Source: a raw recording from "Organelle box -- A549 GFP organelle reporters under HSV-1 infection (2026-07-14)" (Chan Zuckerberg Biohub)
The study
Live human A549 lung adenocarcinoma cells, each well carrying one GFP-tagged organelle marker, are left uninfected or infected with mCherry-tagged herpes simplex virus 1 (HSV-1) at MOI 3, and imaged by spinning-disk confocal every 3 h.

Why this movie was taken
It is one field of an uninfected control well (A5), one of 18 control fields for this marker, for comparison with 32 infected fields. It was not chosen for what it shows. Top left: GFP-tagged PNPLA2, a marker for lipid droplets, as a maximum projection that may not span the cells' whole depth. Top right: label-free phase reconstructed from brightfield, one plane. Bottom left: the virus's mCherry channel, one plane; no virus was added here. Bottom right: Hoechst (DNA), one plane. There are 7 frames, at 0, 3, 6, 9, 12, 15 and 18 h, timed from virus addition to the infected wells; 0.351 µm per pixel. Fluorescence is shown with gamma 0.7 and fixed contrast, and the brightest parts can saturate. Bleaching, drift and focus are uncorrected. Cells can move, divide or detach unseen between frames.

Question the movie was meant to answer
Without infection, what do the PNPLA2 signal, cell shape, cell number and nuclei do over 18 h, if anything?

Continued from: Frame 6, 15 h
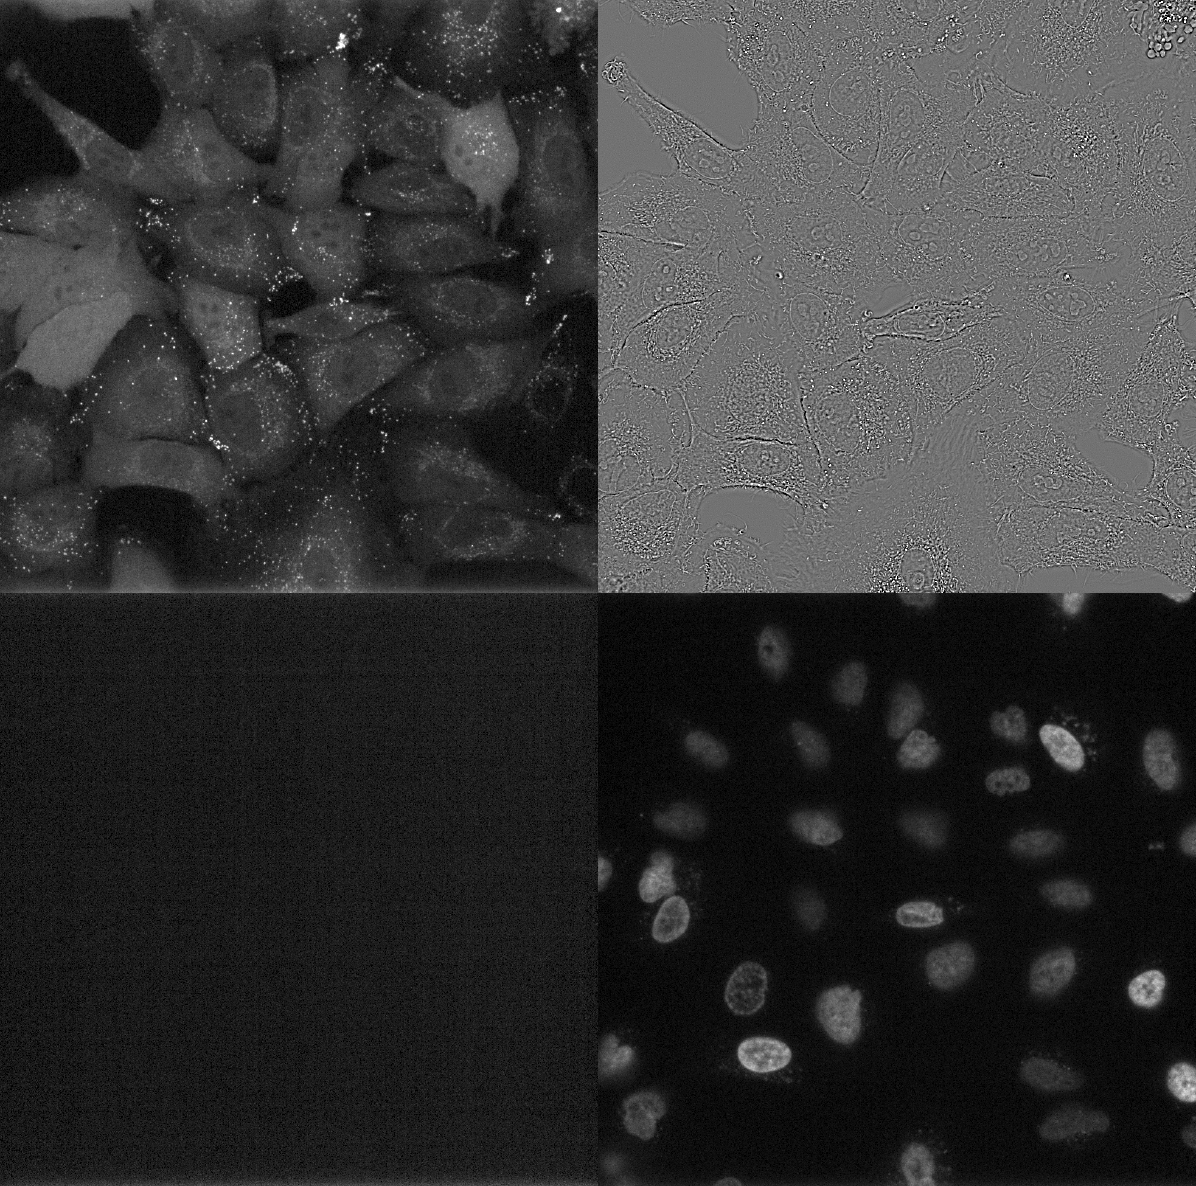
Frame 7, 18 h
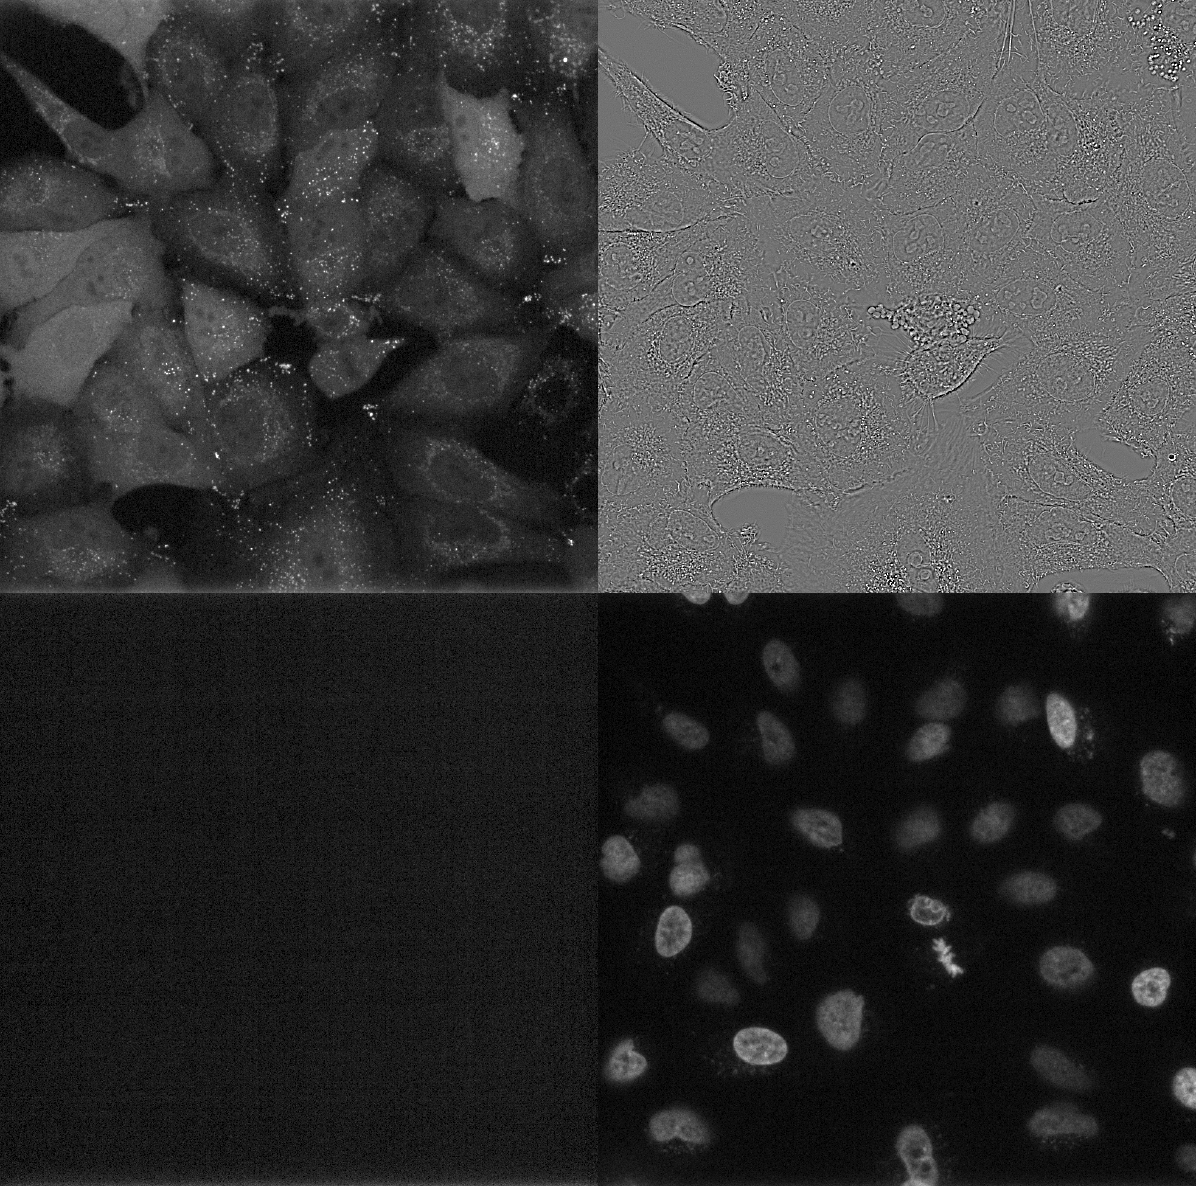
The culture is still cycling at 18 h, and one cell is now caught in metaphase. Just below the blebbed cell, a broad interphase cell has rounded up, exposing open space and leaving fine fibres that probably keep it anchored. Its chromosomes form a ragged, intensely Hoechst-bright plate about 15 µm long, consistent with alignment at the spindle equator, while its PNPLA2 is mostly diffuse with some peripheral puncta.

At the lower left, the broad cell whose nucleus was rimmed and speckled at 15 h has probably divided: two smaller, dim nuclei now share its place, so that texture may have been prophase. The notched nuclei of recent daughters in the upper right have rounded, supporting early G1.

The blebbed cell is blebbing again around a small, rim-stained and now more folded nucleus, so its relaxation was temporary; repeated contraction fits, and its fate remains open. The second blebbing cell, at the upper right corner, is also still blebbing.

Across 18 h without virus, these cells migrate, divide and fill space. PNPLA2 puncta rearrange cell by cell but also fade across the culture: their summed signal is about a third of its 0 h value, although cells now cover half as much area again, while the haze per cell area has dropped by less than a fifth. mCherry stays dark.

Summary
A549 cells keep PNPLA2, a triglyceride lipase, both on droplet-like puncta and in a diffuse or ER-like pool, while migrating and cycling. At 0 h the culture is subconfluent, and puncta are bright and often polarised beside nuclei. By 3 h puncta are smaller and dimmer at a similar count, although haze largely persists. One cell condenses its chromosomes at 3 h and has sister nuclei by 6 h. Another pair appears in late telophase or early G1 at 6 h. Further divisions are inferred from paired small nuclei at 9, 12, 15 and 18 h, and a metaphase plate is visible at 18 h. Daughters probably inherit droplets, then respread as the puncta scatter. Cells extend processes and fill most gaps, although some upper-left space remains. One cell blebs around a rim-stained nucleus, relaxes at 15 h and blebs again at 18 h; its similar nucleus moves less than 10 µm between frames, which favours a single cell, but replacement remains possible.

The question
The movie answers this partly. Cell number and nuclei are the clearest: visible nuclei rise from about 25 to nearly 40, helped by division (3–6 h and 18 h frames), though cells crossing the borders and focus affect counts. Most nuclei stay smooth and oval outside mitosis, with some lobed or notched. Cells go from separated and tailed to a near-continuous sheet, covering about 57% of the field at 0 h and 88% at 18 h, with rounding mainly transient. PNPLA2 puncta become fainter and finer: their summed signal falls to about a third, steepest by 3 h, while haze per cell area falls by less than a fifth. Three other uninfected fields from two wells fall to just under half, so the fading is not peculiar to this field and needs no virus. Bleaching, focus and true redistribution still cannot be fully separated. mCherry stays dark.

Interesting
1. Puncta fade early while haze largely persists, and some left-hand cells stay diffusely bright. Droplet consumption or PNPLA2 release could explain this; uniform bleaching alone, or defocus alone, fits less well. Confidence is high for the fall, low to moderate for the cause. Test with a neutral-lipid dye, full z-stacks, a bleaching control and the PNPLA2 inhibitor atglistatin.

2. The central blebbed cell keeps an unfragmented nucleus for 18 h, so it may contract repeatedly without completing apoptosis. A second blebbing cell enters at the upper right, and similar cells occur in other uninfected fields, so blebbing alone should not be read as a virus effect. Confidence is moderate for persistence, low for mechanism. Test with minute-scale imaging, a caspase-3/7 reporter, a membrane-integrity dye and ROCK inhibition.

3. Small Hoechst-positive dots surround several otherwise intact nuclei, notably at the upper right through 18 h. They tend to coincide with PNPLA2 puncta: local PNPLA2 signal is more than twice as high at the dots as 1 µm away. Dye or autofluorescence in droplets, or in lysosomes or lamellar bodies touching them, is therefore favoured; mitochondrial DNA, micronuclei or mycoplasma would explain the overlap less simply. I am confident of their presence and overlap, not of their identity. Test with LysoTracker, a neutral-lipid dye, an unstained control, DNase treatment after fixation, and mycoplasma PCR.

